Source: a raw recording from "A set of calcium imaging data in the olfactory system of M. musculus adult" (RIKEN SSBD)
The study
In vivo two-photon GCaMP imaging of the adult mouse olfactory system (sensory neuron cell bodies, their axon terminals in bulb glomeruli, mitral/tufted cells), comparing activity during nasal airflow and during odors.

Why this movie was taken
It is one trial of a series on mechanosensory (airflow) responses, not selected for its content. It shows cell bodies of olfactory sensory neurons in the olfactory epithelium; GCaMP (variant not recorded) brightens when calcium rises. The site and an odor of unknown identity are inferred from the folder name 'OE_odor'. Artificial sniffing is inferred at one cycle per 0.6 s. No stimulus or breathing trace exists; odor onset is estimated, not recorded, at about 49 s. Both panels show the same 509 x 24 µm strip, 0.66 µm per pixel. Top: fluorescence, gray, lightly smoothed. Bottom: dF/F against the 42-47 s mean, blurred 3 µm: black no change, red +18%, yellow +48%, white +90% or more, blue -15%, cyan -30%. There are 282 frames, 0.106 s apart, each the mean of 3 scans, covering 30.0-59.8 s of a 60 s recording. Motion and bleaching are uncorrected; airflow may move tissue.

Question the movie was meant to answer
Does calcium in the sensory neuron cell bodies change during artificial sniffing and around the presumed odor period, and if so when and in which parts of the strip?

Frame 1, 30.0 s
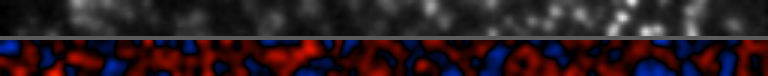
Olfactory sensory neurons fill this strip of epithelium, and GCaMP inside them brightens when calcium rises. Each mature neuron sends a dendrite to the nasal surface, where its cilia carry usually one type of odorant receptor, and an axon to the olfactory bulb. From other work, receptor activation drives Golf and adenylyl cyclase III. The resulting cAMP opens cyclic-nucleotide-gated channels, chloride efflux adds to the depolarization, and spiking opens voltage-gated calcium channels in the soma. Some of these neurons also respond to airflow pressure, apparently through the same cAMP cascade; airflow alone has been reported to drive sensory axons in about half of bulb glomeruli (PMC13116878). The trial therefore asks whether somatic calcium follows artificial sniffing, inferred at one cycle per 0.6 s, and whether a presumed odor near 49 s recruits particular cells.

At 30.0 s no neuron stands out as active. Compact spots several micrometres wide, the size expected of somata, are brightest and most crowded toward one end, which could reflect expression, resting calcium or focal depth rather than activity. Most departures from the 42–47 s reference are under 10%. Small rises cover about two-thirds of the strip, while several of the brightest somata, including a close pair near the crowded end, sit 5–8% low. One moment cannot separate noise, bleaching, slight tissue movement and the phase of a sniff cycle.

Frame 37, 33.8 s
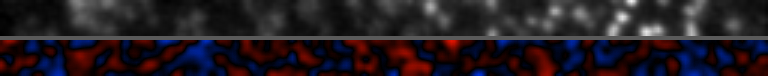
The epithelium brightens and dims once every 0.60 s, the inferred sniff period, although no sensory neuron gives a discrete calcium transient. Averaged over the strip the swing is only about ±2%, but it repeats in every cycle from 30.0 to 33.8 s. It follows cell bodies: several dim somata swing by about ±4–6%, whereas the close bright pair, the lower cell of the bright column and an isolated cell near the crowded end swing by about ±4% in the opposite direction.

This could be airflow-driven calcium, because each inhalation can stretch or press on the cilia. Two groups of neighbouring cells moving in nearly exact opposition fit tissue movement better: as each air pulse pushes the epithelium, probably along the viewing axis, some somata come into focus while others leave it. Sideways displacement is only about 0.02 µm per cycle. Mechanosensory calcium should mainly add to fluorescence and give cell-to-cell differences in phase, so any such component is small or hidden under the movement.

The remaining patchy flicker does not persist on cells and is probably noise.

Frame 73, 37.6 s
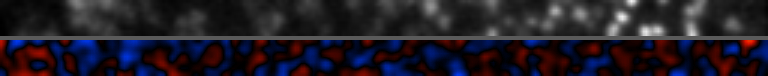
The sensory neurons keep the same sniff-period rhythm, with no cell-specific calcium transient on top of it. Strip-average fluorescence still swings about ±2% every 0.60 s, dim somata by about ±4–6%, and the close bright pair and its antiphase companions by about ±4% the other way. Neither size nor timing changes visibly between 33.8 and 37.6 s.

Averaged over whole cycles, the strip stays within about 1% of reference. The dimmer epithelium therefore does not lose calcium or fluorescence for a second or two at a time; what dips is the low phase of each cycle, and isolated deeper patches come and go within a few tenths of a second, as noise does.

A rhythm this constant argues against a response that adapts or builds up across sniffs. It is what a passive, repeatable displacement of the epithelium by pumped air would give, although a steady, weak airflow response in some neurons could follow the same beat.

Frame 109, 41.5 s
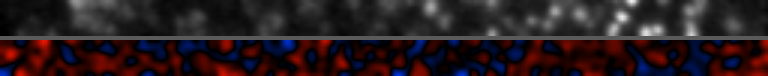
The sensory neurons show no cell-specific calcium response, and the 0.60 s rhythm runs on unchanged. The strip average still swings about ±2%, with dim somata at about ±5–7% and the close bright pair and the isolated cell near the crowded end at about ±4% in the opposite phase. When the isolated cell dips at 40.8 s, it is doing what it does in every cycle as its neighbours brighten.

The epithelium does not drift from low to high fluorescence here. Whole-cycle averages stay within about 1% of reference from 37.6 to 41.5 s. Glances about 0.64 s apart slip slowly through a 0.60 s cycle and turn it into an apparent swing of about 10 s, so a run of low moments near 38.5 s and high ones near 40.5 s says nothing about slow calcium entry.

The opposite phases still favour tissue moving through focus with each air pulse. Real mechanosensory calcium of a few percent cannot be separated from that without an airflow trace or a calcium-independent label.

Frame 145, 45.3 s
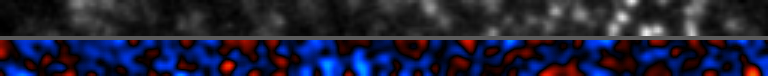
The sensory neurons still show no cell-specific calcium rise; the whole strip continues its 0.60 s rhythm. From 41.5 to 45.3 s the average swings about ±2%, dim somata about ±4–7%, and the antiphase bright cells about ±3%. Most of this interval falls inside the 42–47 s reference, so averages near zero are partly built in, but the rhythm is not.

At 45.3 s the epithelium is at the low point of a cycle, with the average about 2.7% below reference, little deeper than other troughs. The image looks more disturbed because this single moment is about 1.6 times noisier than usual, which produces scattered deep dips as well as isolated rises in the dimmest tissue; less than 3% of the strip is more than 15% down. Grain returns to normal in the next image, about 0.1 s later. A calcium fall shared by many neurons could not begin and end so quickly, so this is a recording irregularity on top of the usual movement, not a neural event.

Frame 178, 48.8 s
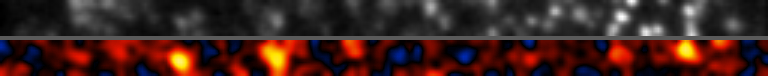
A scattered subset of sensory neurons now raises calcium, the first cell-specific response in this trial. The sniff-period rhythm continues unchanged until 48.3 s. Two dim-half somata and the upper cell of the bright column leave baseline together at about 48.45–48.55 s and reach roughly +50% by 48.8 s. A second wave starts near 48.75 s: the cell at the strip's edge, a bright soma in the crowded end, a soma between it and the dim half, and a spot near the crowded end are up about 15–25%. The close bright pair and many neighbours stay within a few percent.

This patchiness suits an odor, since neighbouring neurons usually express different receptors. Cyclic-nucleotide-gated depolarization and spiking probably drive the calcium entry. The rise begins about 0.5 s before the estimated odor onset, but that estimate was itself taken from signal timing, so agreement is not independent proof of odor; a pressure change at valve opening could also excite neurons.

These rises far exceed the few-percent rhythm, appear on fixed somata and do not reverse within a cycle, so movement through focus cannot explain them. Weaker rises between cells may be out-of-focus processes.

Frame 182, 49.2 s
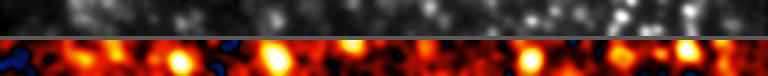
The responding sensory neurons keep accumulating calcium, and more join, so this is now a convincing cell-specific response. The two dim-half somata and the upper cell of the bright column climb from about +50% to about +90% by 49.2 s, where the display begins to clip. The soma between the dim half and the crowded end, only about +15% at 48.8 s, overtakes slower cells and reaches the same level by 49.2 s; the cell at the strip's edge goes from about +24% to +72%. Two somata in the far dim end, barely raised at 48.8 s, are near +40%. The close bright pair still does not change.

Staggered starts, about 0.3 s between the first group and the second and longer for the far dim-end cells, could reflect lower receptor affinity, later odor arrival or slower build-up of cAMP to spike threshold. Calcium entry clearly outpaces clearance, although GCaMP's own lag smooths the rise.

Several somata jump between 49.1 and 49.2 s. That is when every cycle's tissue movement also brightens them, so only part of the jump can be new calcium, perhaps from a fresh sniff of odor. At 49.2 s weaker rises also spread between cells, probably from out-of-focus neurons plus that movement.

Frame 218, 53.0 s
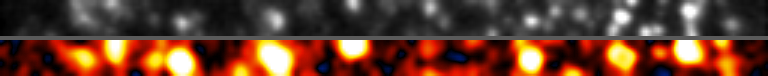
The recruited sensory neurons reach and hold peak calcium about 3 s after onset, and their time courses then begin to diverge. The edge cell, already responding at 48.8 s, reaches the relative-change display ceiling by 49.8 s. Raw fluorescence, unclipped in most somata, shows what the ceiling hides: the edge cell and the late-starting soma crest near 51.2–51.5 s and are 10–15% below peak by 53.0 s, while the two dim-half somata crest near 51.5–52.5 s and remain close to peak. Two far dim-end somata build more slowly, to about +70% and nearly +90%. The bright crowded-end soma peaks near +65%, but its centre probably reaches the recording's own limit, so this is a minimum. Two weaker spots at the opposite edge grow from about 49 s to +55–60% near 51 s and slip to about +45%; a spot near the crowded end falls from about +75% to +50%.

Persistence this long suggests continued cAMP signalling and spiking, probably with odor still present, as one burst would already be decaying. The early fading could be adaptation, perhaps calcium–calmodulin desensitizing the cyclic-nucleotide-gated channels.

The climb is stepped every 0.6 s (near 49.1, 49.8 and 50.3 s), but tissue movement brightens cells at the same phase and explains much of each step, so sniff-by-sniff odor delivery is possible rather than shown. The unresponsive close pair fits receptor selectivity.

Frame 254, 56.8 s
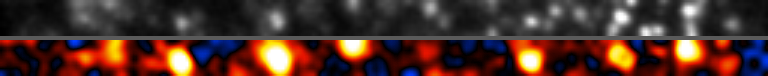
The sensory neuron response is now waning in nearly every recruited cell, fastest in the weakly driven ones. The most active somata stay at the relative-change ceiling through 56.8 s, but their raw fluorescence falls: relative to their own peaks, the two dim-half somata retain about three-quarters to nine-tenths of the rise, the late-starting soma about three-quarters and the edge cell about 60%. In the far dim end, one soma declines steadily from about +60% to +33% and its neighbour at the strip's edge from about +85% to +60%. Several weaker spots keep only 20–36% of their peak. The crowded-end soma eases from about +62% to +49%.

Calcium extrusion therefore now exceeds entry across the responding population. In these neurons Na+/Ca2+ exchange contributes to removal (PMC3352878), and the exchanger NCKX4 has a critical role in ending olfactory signals (PMC7949085). Falling odor concentration would release low-affinity receptors first, and adaptation of cAMP signalling could add to this; no stimulus trace separates them.

The 0.6 s rhythm persists throughout and makes single moments look like sudden drops. In responding cells it grows roughly in proportion to their fluorescence, as movement would make it. Diffuse signal between cells recedes slowly, from about +4–5% to +2–3%, tracking the neurons and so probably largely their out-of-focus light.

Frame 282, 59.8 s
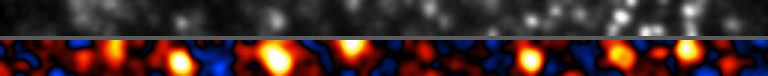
The recruited sensory neurons keep losing calcium but remain well above baseline when the recording ends, about 11 s after their response began, so full recovery is not captured. Many of the strongest still look pinned at the relative-change ceiling, yet by 59.4 s their raw fluorescence rise is down to about 60–75% of peak in the two dim-half somata, about two-thirds in the late-starting soma and under half in the edge cell. The upper cell of the bright column falls below the ceiling as well. The weaker edge neuron in the dim end slips from about +60% to about +47%, the crowded-end soma from about +49% to +41%, and the far dim-end soma from about +33% to +21%. A weak spot near the crowded end is almost back to reference.

Extrusion therefore exceeds entry even in the strongest cells, though slowly, which suggests lingering odor or prolonged cAMP signalling rather than a clean end of stimulation. The close bright pair remains near reference, consistent with receptor selectivity.

The 0.6 s rhythm is still present at about ±2% in the strip average. The edge cell's brief dip near 59.3 s and rebound, and the rise and fall of diffuse signal between cells, belong to this cycle, on top of a slow background decline. The bright pair still swings opposite to its neighbours, so the rhythm remains better explained by air-driven movement than by calcium.

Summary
Each olfactory sensory neuron detects odor on cilia at the nasal surface. From other work, its receptor drives cAMP production, channel opening and spiking, and calcium then enters the soma, where GCaMP reports it. Airflow can excite some of these neurons through apparently the same cascade.

From 30.0 to 48.3 s no soma showed a clear transient, but the whole strip brightened and dimmed every 0.60 s. The average swing was about ±2%; dim somata swung about ±4–7%, while several bright cells, including a close pair, swung about ±4% in opposite phase. This probably reflects tissue moved through focus by each air pulse. Scattered somata then began to rise at about 48.45 s, reached +50% by 48.8 s and about +90% by 49.2 s, and others followed from 48.75 to about 49.2 s. Many neighbours, including the close pair, did not respond, as expected if receptor type decides who responds. Most responders peaked between about 51 and 52.5 s and then declined, weak ones fastest, probably as extrusion overtook entry. The strongest kept roughly 45–75% of their peak rise at 59.4 s, so recovery was not captured.

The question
Around the presumed odor, the answer is clearly yes. The responders are two dim-half somata, an edge cell, a soma between the dim half and the crowded end, the upper cell of the bright column, a bright crowded-end soma, two far dim-end cells and several weaker spots. Three other trials of the same strip repeat the onset of the main responders to within about 0.1 s.

During sniffing, fluorescence does follow a 0.60 s rhythm, in all four trials and throughout each of them, but the movie does not show that this is calcium. Its two opposite phases, its repeatable map and its growth in proportion to each cell's brightness point to movement. A mechanosensory calcium signal of a few percent could be hidden beneath it. Without a stimulus trace, odor cannot be separated from an airflow change at odor delivery.

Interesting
1. Responders start at different times: one group at about 48.45–48.55 s, another about 0.3 s later, far dim-end cells later still, in the same order in other trials. Receptor affinity, odor access or cAMP build-up could set this delay. The stagger is well supported, its cause is not. Trials at several concentrations, with a recorded odor trace, would test it.

2. The rise climbs in steps of about 0.6 s. Part of each step is the sniff-period movement, but separate sniffs may also deliver odor in pulses. I am unsure how much is calcium. A second, calcium-independent label and a pressure trace would separate them, and would also show whether the rhythm before odor contains mechanosensory calcium.

3. Weak responders lose most of their rise by about 57 s while strong ones keep more than half. Low-affinity receptors may lose odor first, or cells may adapt differently. The difference is clear; longer recordings and varied pulse lengths would explain it.

4. Some of the brightest resting somata, notably the close pair, never respond, while several dim ones rise strongly. Receptor mismatch is the simplest reason, but high resting calcium or indicator level could reduce their relative change. An odor panel and forskolin, a direct cAMP stimulus, would test it.

